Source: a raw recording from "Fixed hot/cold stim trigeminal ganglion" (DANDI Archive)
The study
Two-photon calcium imaging of larval zebrafish while flowing water is warmed and cooled in a fixed sequence, to study how trigeminal ganglion neurons (somatosensory neurons of the head) respond to hot and cold. The study description also names the lateral hypothalamus.

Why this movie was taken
It is one of several planes per fish, each with its own run of the sequence; not chosen for what it shows. Fish 50, 5 days old, nac -/-; Elavl3-H2B:GCaMP6s: neuronal nuclei brighten as calcium rises. The file name says 'vglut', possibly a second label. Single panel, one plane (index 2) aimed at the trigeminal ganglion; neighbouring brain and ganglia may be included, and nothing is labelled. 198 frames, 5.4 s averaged each, 0-1073 s; 0.434 µm per pixel (field about 167 µm). Brief events are blurred; no motion or bleaching correction; sideways or depth shifts can mimic activity. Fixed contrast. Water (°C at s, roughly linear between): 24.9 at 0, 24.3 at 29, 19.4 at 79, 25.6 at 117, 24.7 at 137, 30.9 at 174, 29.2 at 196, 33.9 at 224, 31.8 at 320, 19.2 at 414, 18.4 at 498, 25.0 at 544, 25.6 at 627, 32.1 at 664-732, 25.8 at 810, 24.5 at 870, 19.0 at 923, 18.4 at 971, 28.9 at 1023, 25.9 at 1053, 31.3 at 1073.

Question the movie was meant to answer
Does fluorescence of individual nuclei change with water temperature, and if so which cells, when and in which direction?

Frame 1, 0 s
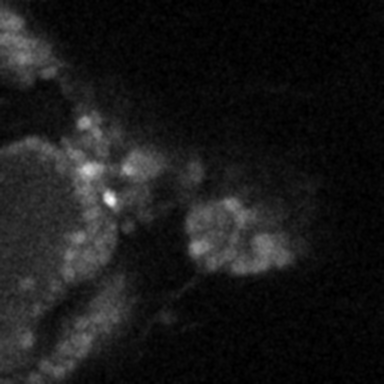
Trigeminal ganglion neurons carry touch, chemical and temperature signals from the larva's head: each sends a peripheral axon into the skin and a central axon into the hindbrain. In other larval zebrafish work, some of these neurons are excited by heat, partly through Trpv1; how cold is encoded is less settled. Firing admits calcium, which spreads into the nucleus, where H2B-GCaMP6s reports it with a lag and a slow decay. The experiment will cool and warm the water to see which nuclei follow temperature, its direction of change, or neither.

This plane cuts brain tissue, where packed nuclei border a dimmer, nearly nucleus-free region that is probably neuropil, and compact cell clusters lie outside it. The large two-lobed lateral cluster, about 47 µm long, is probably a sensory ganglion, perhaps the trigeminal; the smaller group nearer the brain is another candidate, and neither is labelled.

At 24.9 °C, before the first cooling, most nuclei sit at a modest, uneven level. One nucleus at the brain's edge is by far the brightest, with a few others moderately bright nearby and in the lateral cluster. They may be active at rest or simply carry more indicator; only their change with temperature can tell.

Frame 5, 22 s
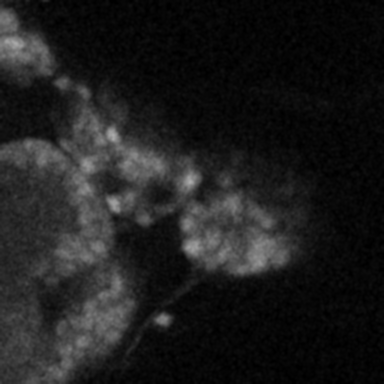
Nothing here can yet be read as a temperature response: the water has drifted only about half a degree, and the tissue is settling to a new depth, so different cells enter the plane. Brain, ganglion-like clusters and the cells between them all change outline together, fastest in the first 5 s, which a shift explains better than calcium. The very bright nucleus at the brain's edge is much dimmer by 5 s. By 22 s the moderately bright spot there lies about 2.5 µm away, so it is perhaps a neighbour entering the plane as the first cell leaves it, though decay of earlier activity cannot be excluded.

The lateral cluster now appears as one nearly continuous mass of nuclei, so its two-lobed form was partly a matter of depth. A strand now links it to the cells nearer the brain, and a thin process at its edge comes into clearer view beside an isolated nucleus. Because H2B confines GCaMP to nuclei, these fibres are perhaps nerve carrying the possible second label, or autofluorescent tissue.

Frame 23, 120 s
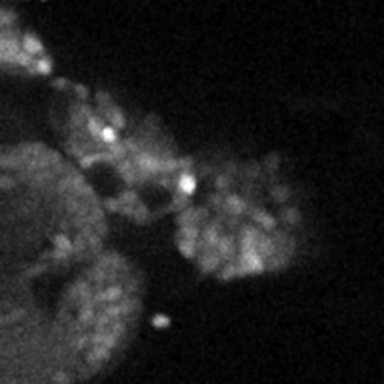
Two single neurons fire strongly during the first cooling, one after the other, while most cells, including nearly all of the lateral cluster, show no matching change. A nucleus in the group between brain and lateral cluster is intensely bright by 38 s (about 23.4 °C), then fades to near its starting level by 71 s although the water is still cooling. By then (about 20 °C) a nucleus in the thin chain of cells beyond that group has lit up; it fades through 103 s during rewarming. Their neighbours hold their outlines at 38-71 s, so these are probably real calcium transients. The first could signal the start of cooling and the second deeper cold, but spontaneous activity fits equally well until cooling is repeated.

A brief depth shift at 87 s largely reverses by 103 s. By 120 s a larger one has recast the brain and lateral cluster and removed the thin process, so the bright nuclei beside the lateral cluster and within the inner group, near the first responder, cannot yet be assigned to rewarming.

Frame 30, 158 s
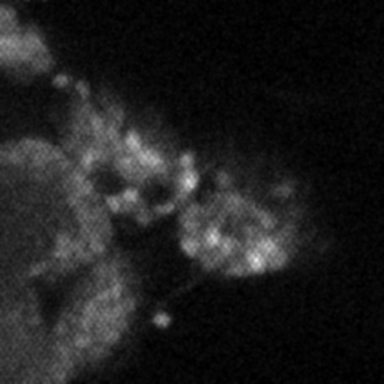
Warming may now be recruiting the first sensory neurons, but tissue movement still limits that reading. The water cools slightly to 24.7 °C at 137 s, then heats to about 28 °C. Between 153 and 158 s, two or three nuclei in the lateral cluster and one in the inner group brighten while most neighbouring outlines hold. They are candidate heat responders, to be tested against further warming.

A nucleus in the thin chain brightens modestly at 147-153 s and begins to fade by 158 s. If it is the cell that lit up near 20 °C, a purely cold-driven response becomes less likely.

The bright inner-group nucleus falls almost to its neighbours' level within 5 s, before heating; calcium decay or a small shift could explain this. The nuclei beside the lateral cluster and at the far edge of the tissue beyond the chain peak around 125-131 s, then dim. From 142 s the brain and lateral cluster change outline and the thin process returns, so that dimming cannot be called inhibition by warmth.

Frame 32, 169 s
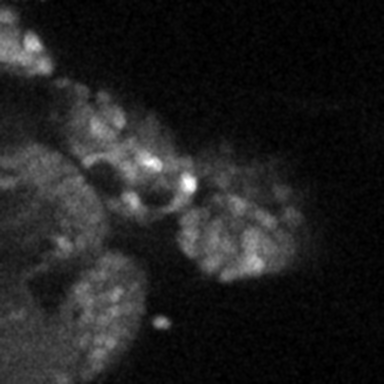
Several neurons look recruited as the water warms from about 28 to 30 °C, but the tissue is probably returning to an earlier depth. The nucleus beside the lateral cluster brightens sharply by 163 s and stays bright, one in the middle of the inner group climbs through 169 s, and one at the tissue edge beyond the chain reappears. Over the same 11 s the brain's outlines redraw and the thin process vanishes, much as at 120 s, when nuclei at similar sites looked bright before any heating. That recurrence favours cells moving into the plane, though heat-driven calcium could add to it.

The lateral cluster's candidate heat responders dim instead: the central one loses its peak by 163 s and the one near the outer margin weakens, despite continued warming. Sustained heat excitation is thus less likely, though adaptation or loss of focus remains possible.

The two dark, nucleus-free spaces in the inner group, about 15 µm across, are perhaps blood vessels running between the ganglion cells.

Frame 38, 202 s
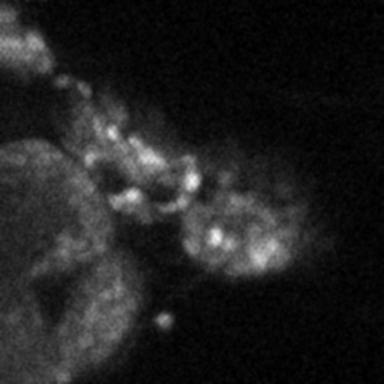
The lateral cluster again contains a candidate heat-activated neuron, although it appears as the tissue changes depth. Between 196 and 202 s, as the water rewarms from 29.2 to about 30 °C, a nucleus near the cluster's centre becomes bright, with a weaker neighbour. The brain and cluster redraw at the same step, and the nucleus at the far tissue edge dims, so one frame cannot separate new calcium from cells entering the plane. If this is the central candidate from 153-158 s, its loss by 163 s was probably loss of focus; I should not have taken that as evidence against sustained heat excitation.

From 169 to 196 s, most neurons show no clear response as the water peaks at 30.9 °C and eases. Small changes at 180-185 s largely reverse with the tissue outlines. The nucleus beside the lateral cluster stays bright throughout, so it does not visibly follow this mild cooling, although slow decay of the nuclear indicator could hide a brief drop in firing.

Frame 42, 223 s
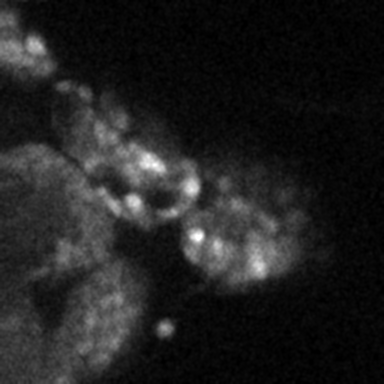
The lateral cluster now gives its clearest candidate heat response so far. A nucleus at its margin facing the inner group, weak at 207 s (about 31 °C), rises by 212 s and is intensely bright at 218 s (about 33 °C), hotter than any water so far. Adjacent nuclei change far less, so heat-driven calcium entry is more likely than movement alone. It dims slightly by 223 s although the water is still warming. Adaptation could explain that, but so could a small shift, and only repeated heating can separate a heat threshold from chance firing.

The central candidate loses most of its brightness by 207 s as the thin process reappears, and recovers only partly by 218-223 s. Movement again probably contributes, so it does not reliably follow heat. The nucleus at the far tissue edge brightens at 223 s, but it has come and gone with depth before. Most other neurons, including the steadily bright ones in the inner group, do not clearly follow the warming.

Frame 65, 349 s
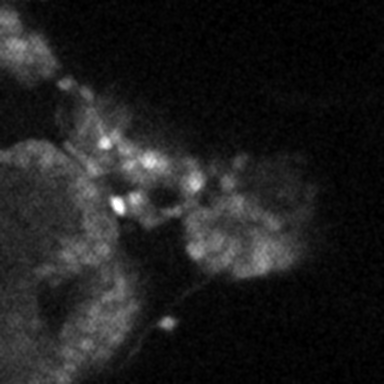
The heat candidate at the lateral cluster's inner margin does not stay active in hot water: its nucleus is bright to 240 s, then fades to near its neighbours by about 256 s, with the water still above 32 °C. Adaptation or a single burst would fit, but the tissue changes depth from about 250 s, so movement may contribute. The cluster's outer bright nucleus and the one at the far tissue edge also fade as the thin process returns.

A different neuron, on the brain side of the inner group, climbs from dim at 245 s to intensely bright by about 310-327 s. Its neighbours stay nearly steady, and it is far brighter than at similar depths earlier, so calcium entry is likely. Most of the rise comes while the water is almost steady near 32 °C, so slow recruitment by sustained heat or spontaneous firing fits better than relief from heat.

Other cells fire briefly in this hot water. A nucleus where the inner group faces the thin chain peaks at 272 s and again at 305 and 338-343 s. The chain nucleus of the first cooling is intensely bright for one frame at 289 s, which argues against cold selectivity. From 338 s a third nucleus, about 5-6 µm from the first of these, lights up as the water falls below 30 °C. It is a candidate cooling responder, but still a single event.

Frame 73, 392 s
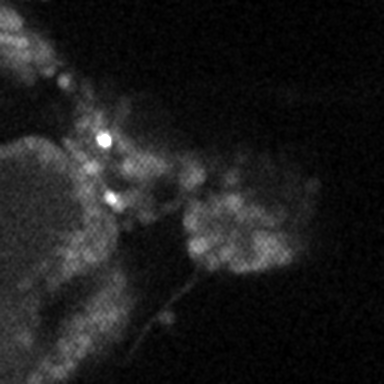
The neuron where the inner group meets the thin chain is now the strongest candidate cooling responder. Its nucleus brightens steeply between 354 and 365 s, as the water falls from about 27 to 26 °C, and stays intensely bright to 392 s (about 22 °C). Most surrounding nuclei hold steady or dim, so movement alone is unlikely. The rise began in warm water, so if temperature drives it, the cell probably senses the fall from heat rather than absolute cold. Continued firing or slow indicator decay could sustain the plateau; spontaneous activity remains possible.

The brain-side neuron loses much of its brightness by 365 s, so cooling does not sustain its signal. The bright spot at 392 s lies about 3 µm away, with a dimmer body beside it, and may be an adjacent nucleus.

The middle inner-group nucleus and the one beside the lateral cluster fade gradually. Waning heat drive would fit, but the isolated nucleus by the thin process fades too and the brain redraws, so depth drift probably contributes.

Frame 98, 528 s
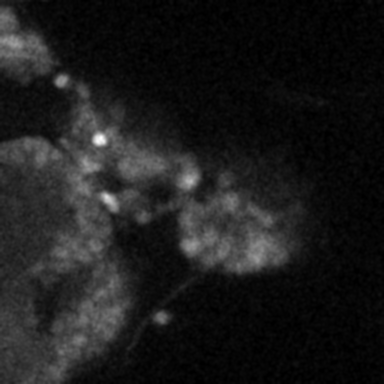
The candidate cooling neuron, where the inner group meets the thin chain, adapts or falls silent in steady cold, then fires again on rewarming. Its nucleus stays intensely bright to about 447 s, well after the water levels off near 19 °C, fades through 458 s and is lost among its neighbours by 507 s. This fits a response to falling temperature, prolonged by lingering firing or indicator decay. At 517 s (about 21 °C) a nucleus at the same site, within 0.2 µm, is intensely bright again, peaks at 523 s and is already fading at 528 s. Tissue depth changes little as it lights up, so the same cell very probably fires during rewarming. My cooling label was too narrow: it may respond to change in either direction, or fire spontaneously. The thin-chain nucleus of the first cooling brightens with it at 523 s.

Two neighbours light up briefly, one at the brain's edge at 414-419 s and one touching the candidate on its chain side at 425-430 s, so late cooling or early cold may recruit other cells.

On the brain side, the bright spot is now mainly the one about 2.5 µm from the heat-active nucleus. It flashes repeatedly from 392 to 523 s, mostly in nearly constant cold, so temperature alone does not set its signal. The nucleus beside the lateral cluster brightens from 447-458 s as the tissue slowly changes depth, which probably explains it.

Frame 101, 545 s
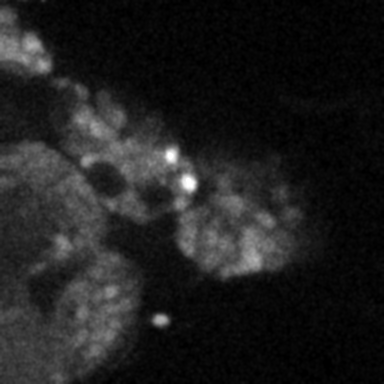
Rewarming from about 23 to 25 °C may be exciting a few neurons where the inner group faces the lateral cluster, but the tissue is changing depth at the same time. The nucleus beside the lateral cluster brightens at each step, while the thin process vanishes, the isolated nucleus brightens and the brain redraws. The same pairing occurred at 120 and 163 s, so cells returning to the plane explain much of it, though all three episodes also involved warming.

The best candidate for new calcium entry is a nucleus at the inner group's outer edge, modest at 539 s and intensely bright at 545 s while its neighbours change little. Another, closer to the lateral cluster, is bright only at 539 s; a brief burst or a nucleus crossing the plane would both fit.

The candidate cooling neuron is dim by 534 s. It was already fading at 528 s, and it was visible at similar depths when it fired at 343-349 s, so its burst has probably ended rather than slipped wholly out of view; the tissue's redrawing may hasten the loss. The brain-side pair fades too, but that cannot be separated from the change of depth.

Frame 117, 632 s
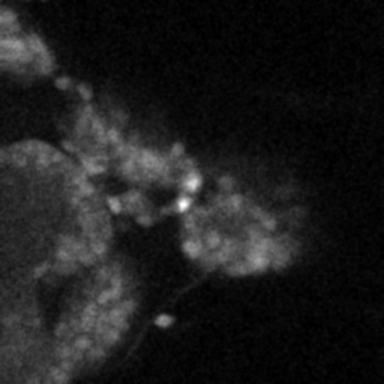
Nearly steady water at 25.0-25.6 °C serves as a control, and several neurons fire without a temperature step. The nucleus at the inner group's outer edge, intensely bright to 556 s, is dimmer at 561 s, intensely bright again at 566-572 s and dim by 588-594 s. A nucleus in the inner group on its chain side flares at 566 s, and one at the first cooling's early-responder site flares at 599 s. The brain holds its outlines through most of this, so these are probably spontaneous calcium transients, although a very small shift across a nucleus is possible. Calling the outer-edge cell the best candidate for excitation by rewarming now looks premature, and the first responder may also fire without cooling.

The nucleus beside the lateral cluster stays intensely bright to 605 s, so it needs no continuing warming; tonic activity or high indicator content would fit. From 605 s the thin process returns, and this nucleus dims as the tissue drifts, before heating begins.

A nucleus just next to it, on the lateral-cluster side, near where one appeared at 539 s, is bright by 626 s and brighter at 632 s (about 26.5 °C). It appears before heating could drive it, so spontaneous firing or entry into the plane is more likely than early heat excitation.

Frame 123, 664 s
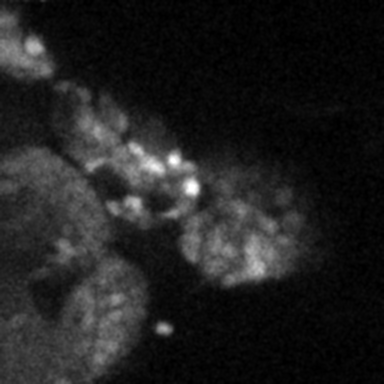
Heating from about 26.5 to 32 °C probably excites one inner-group neuron, and may recruit several more once the tissue starts to move. A brain-side nucleus, at or near the site that brightened in hot water by 327 s, climbs from 637 s to a peak at 654 s (about 30 °C) while the brain largely holds its outlines, so calcium entry is likely. It dims by 659 s as heating continues; adaptation or the depth shift could explain that. Its neighbour brightens from 648 s and stays bright.

At 659-664 s the nucleus beside the lateral cluster, the one at the inner group's outer edge and several in its middle brighten together. The thin process vanishes, the brain redraws and the far-edge nucleus reappears, so cells entering the plane again compete with heat-driven firing.

The nucleus bright on the lateral-cluster side at 632 s fades by 643 s, so rising heat does not sustain it. The lateral cluster's inner-margin heat candidate has not repeated its response by 32 °C.

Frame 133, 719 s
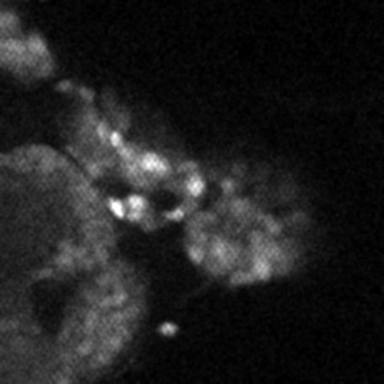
Steady heat at about 32 °C probably keeps exciting one brain-side neuron of the inner group. The nucleus nearest the brain is dim at 670-681 s, climbs through 692-708 s and is intensely bright by 719 s. The tissue drifts in depth throughout this climb, so movement contributes. At a similar depth in 25 °C water at 610-615 s, however, the nucleus was much dimmer, so calcium entry remains likely. A slow rise at this site also occurred in hot water by 327 s, which favours recruitment by sustained heat. Its neighbour stays bright.

The neuron at the inner group's outer edge loses its signal by 692 s without any cooling, consistent with its intermittent activity in steady 25 °C water. The nucleus beside the lateral cluster stays bright to 708 s, then dims as the tissue shifts.

At 719 s a nucleus brightens about 5 µm from the candidate cooling neuron, at the site of the first cooling's early responder. If it is that cell, it is active in steady heat as well, though its brightening coincides with loss of the far-edge nucleus, so entry into the plane competes. A central lateral-cluster nucleus brightens briefly at 714 s, but the cluster shows no strong or sustained heat response.

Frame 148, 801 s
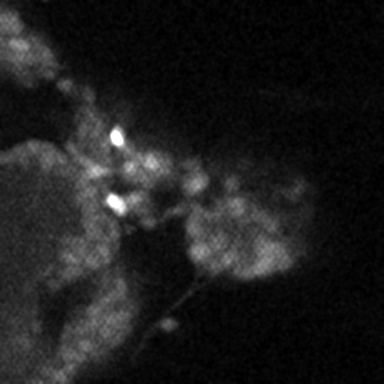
Cooling from 32 to about 26.5 °C coincides with a burst of activity in several neurons in turn. In the lateral cluster, the same nucleus that fired near 33 °C, within 0.4 µm, is intensely bright at 763-773 s (about 30.5 to 29.5 °C), fading at 779 s and lost by 784 s. The tissue holds its outlines until 773 s, so this is likely calcium entry, and heat alone does not drive the cell. A neighbour brightens from 768 to 784 s, then fades.

Where the inner group meets the thin chain, the candidate cooling neuron is intensely bright from 779 to 790 s (about 29 to 28 °C), at its earlier site within 0.2 µm. The same cell thus fires in both falls from heat, at similar temperatures. The thin-chain nucleus brightens with it, most at 790 s. As both fade, the first cooling's early responder, about 5 µm away, is intensely bright at 795-801 s; at similar depths during the earlier fall from heat it was dim, so calcium is likely. Three cells with earlier cooling responses therefore fire within about 20 s of one another. All three have also been active at other times, so cooling is not their only drive.

The brain-side nucleus stays intensely bright throughout cooling, and its close neighbour joins it by 795 s, weakening my sustained-heat reading, although slow indicator decay may contribute. The cell beside that pair and the inner group's middle nuclei dim, partly through movement.

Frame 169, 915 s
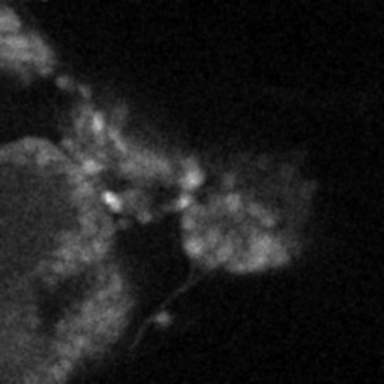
The neurons recruited during the fall from heat fall silent as cooling slows: the early-responder site, bright at 801 s, fades by 817 s and is lost by 828 s (about 25 °C). It and the candidate cooling neuron stay dark to 915 s although cooling quickens again after 870 s, so falling temperature alone does not drive them. Sensitivity to a fall from heat remains possible, as does spontaneous firing.

A lateral-cluster nucleus fires briefly in nearly steady mild water: it is bright at 828 s (about 25.4 °C), weaker at 833 s and gone by 839 s, with tissue depth almost constant. It is at the site of the neighbour that lit up to 784 s, so it does not need a steep fall in temperature. A nucleus at the brain's edge is bright from 806 to 828 s, peaking at 817-822 s.

The brain-side neurons dim to 861 s in mild water, brighten at 877 s (about 24 °C), then dim during further cooling, again arguing against heat selectivity. A nucleus on the chain side of the inner group lights up at 899-904 s (about 21 °C). It lies about 24 µm from the thin-chain nucleus that fired deep in the first cooling, which stays dark here, so that response does not repeat. Another, between the inner group and lateral cluster, appears at 877 s, fades by 893 s and returns by 904 s.

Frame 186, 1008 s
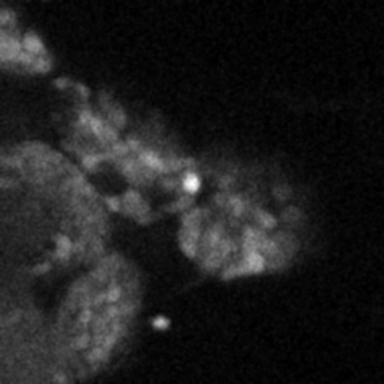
Two neurons probably fire in steady cold, before any rewarming. Near 18.5 °C, a brain-side nucleus and one nearer the chain brighten steeply between 953 and 959 s while the brain largely holds its outlines. The chain-side signal is already falling by 970 s in unchanged cold, so warming did not end it. It lies within about 0.6 µm of the nucleus that lit up at 425-430 s in the previous cold plateau and about 3 µm from the one bright at 904-915 s. It is perhaps one cell firing briefly in each long cold period, though two bursts could be chance. The brain-side nucleus stays bright to about 975 s and dims by 991 s. The tissue moves deeper from 970 s, so its fall cannot be credited to warming. It is the member of the close pair that also flashed in the earlier cold, not the one brightest in heat.

A nucleus at the brain's edge brightens at 975-986 s, as rewarming begins. It was also bright at 414-419 s in cold and 806-828 s in mild water, and it comes into view when the tissue lies deep.

By 1008 s (about 28 °C), the nucleus beside the lateral cluster is intensely bright. Yet the isolated nucleus brightens too, the brain redraws and the thin process nearly vanishes, as in earlier warmings. Temperature may itself displace the preparation, perhaps through thermal expansion, so this cell's apparent warm response is probably movement. The lateral cluster shows no clear thermal response.

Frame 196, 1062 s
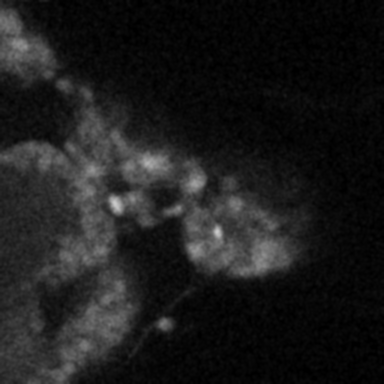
The second warming may excite a few inner-group neurons briefly. Near 29 °C at 1019 s, a nucleus at the group's outer edge and one next to the lateral cluster's bright neighbour are at their brightest. Both are much weaker by 1029 s, with the water still above 28 °C. The brain's outlines and the tissue depth are nearly the same at those two times, so short calcium transients fit better than a shift. The second cell has flared before in rewarming, early heating and cold, so heat is not its only drive. Another, in the lower middle of the group, brightens more slowly to about 1035 s, then fades.

The brain-side neuron becomes bright between 1046 and 1051 s, late in mild cooling, but the tissue is moving rapidly to a deeper level. This nucleus has been dim whenever the tissue lay as it did before 1046 s, so its reappearance probably reflects depth more than new firing.

By 1062 s (about 28 °C) a lateral-cluster nucleus appears, at the site that fired at 784 and 828 s, while the nucleus beside that cluster dims, the brain redraws and the thin process returns. This shift runs opposite to earlier ones during warming, but tissue depth has followed water temperature with a lag of about 14 s throughout. The shift is therefore probably the delayed effect of the cooling from 1023 to 1053 s, which supports thermal displacement of the preparation.

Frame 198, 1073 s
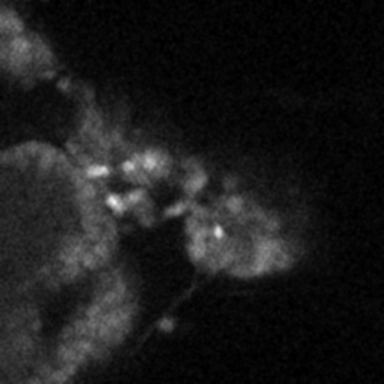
Rapid rewarming from about 28 to 31 °C coincides with renewed signal in a neuron at the brain's edge. Its nucleus, or a pair of touching nuclei, brightens by 1068 s and more at 1073 s. The tissue is still moving deeper to 1068 s, where this site tends to come into view, so movement contributes. The same site was also bright near 19 °C (414 s), in mild water (817 s) and at the start of rewarming (980 s), so heat selectivity is unlikely and spontaneous firing fits better. A nucleus at the brain-facing end of the inner group's upper cells also brightens, between 1062 and 1073 s, partly as the tissue shifts.

The lateral-cluster nucleus dims at 1068 s and is bright again at 1073 s, at a nearly constant final depth. Brief repeated calcium transients would fit, as when this site flared at 828 s in nearly steady water; a small sideways shift remains possible. The nucleus beside that cluster dims despite strong warming, further weakening its apparent warm response.

Over the whole sequence, individual neurons clearly change their calcium, but this plane shows no cell that follows heating or cooling reliably enough to be called a thermosensor.

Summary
Trigeminal neurons carry touch, chemical and temperature signals from the head skin to the hindbrain. Firing admits calcium, and H2B-GCaMP6s reports it in the nucleus with some delay. In this plane, activity was sparse: single neurons fired at different times while most changed little. In the first cooling, an inner-group neuron (33-54 s) and a thin-chain neuron (65-82 s) fired in turn. A third, where the inner group meets the chain, fired during the fall from heat (343-452 s). All three fired close together in the next fall from heat (779-817 s), but each was also active at other times. A lateral-cluster neuron fired near 33 °C (218-240 s) and again in cooling (763-779 s). On the brain side, two nuclei about 2.5 µm apart probably alternate, one brightest in heat (by 327 and 719 s), the other flashing in cold (392-523 and 959-975 s). Depth shifts repeatedly changed which cells were in view.

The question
Partly. Individual nuclei changed brightness, often while tissue depth was nearly constant, so many of these changes are probably calcium. None followed temperature reliably. The best cooling candidate is the neuron where the inner group meets the chain: it fired in both falls from heat, starting near 30-29 °C, at the same place within 0.2 µm. It also fired during rewarming (517-528 s) and stayed dark as cooling resumed at 870 s. The first responder also flared in steady 25 °C water (599 s), and the chain neuron in steady heat (289 s). A chain-side nucleus lit up briefly in each long cold plateau (425-430 and 959-964 s), perhaps one cold-responsive cell. The lateral cluster's heat candidate is not heat-selective, since it fired in cooling. The nucleus beside the lateral cluster mainly follows tissue depth. I found no convincing inhibition. Spontaneous firing is a strong alternative: other larval zebrafish work reports strong spontaneous calcium transients in trigeminal neurons (PMC10423815).

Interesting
1. Three neurons active in earlier cooling fired within about 20 s of one another at 779-801 s, and two of them also fired together on rewarming (523 s). They may share a drive from changing temperature, or from touch or movement. The events are fairly certain; the common drive is a guess. Repeating the same ramp many times, with trigeminal and lateral-line labels, would test it. In other work, flow drove some anterior lateral-line neurons but no trigeminal neurons, and the two ganglia lie side by side (PMC10423815), so ganglion identity matters here.

2. The lateral cluster is mostly quiet, but not silent: one nucleus fired near 33 °C and in cooling, and another fired in cooling (784 s), in mild water (828 s) and probably in the last rewarming (1062-1073 s). The cluster may need stronger heat or another stimulus, or belong to a different ganglion. Trigeminal markers, touch, mustard oil and hotter water would separate these options.

3. Tissue depth follows water temperature with a lag of about 14 s (correlation about 0.8 after removing slow drift), and two other planes of this fish do the same, with a lag of 14-16 s. Thermal displacement of the fish, its mount or the optics would explain this better than irregular muscle activity, though the cause is not shown. It makes cells appear to respond to warming. Volumetric imaging with a calcium-insensitive nuclear label would separate depth from calcium.

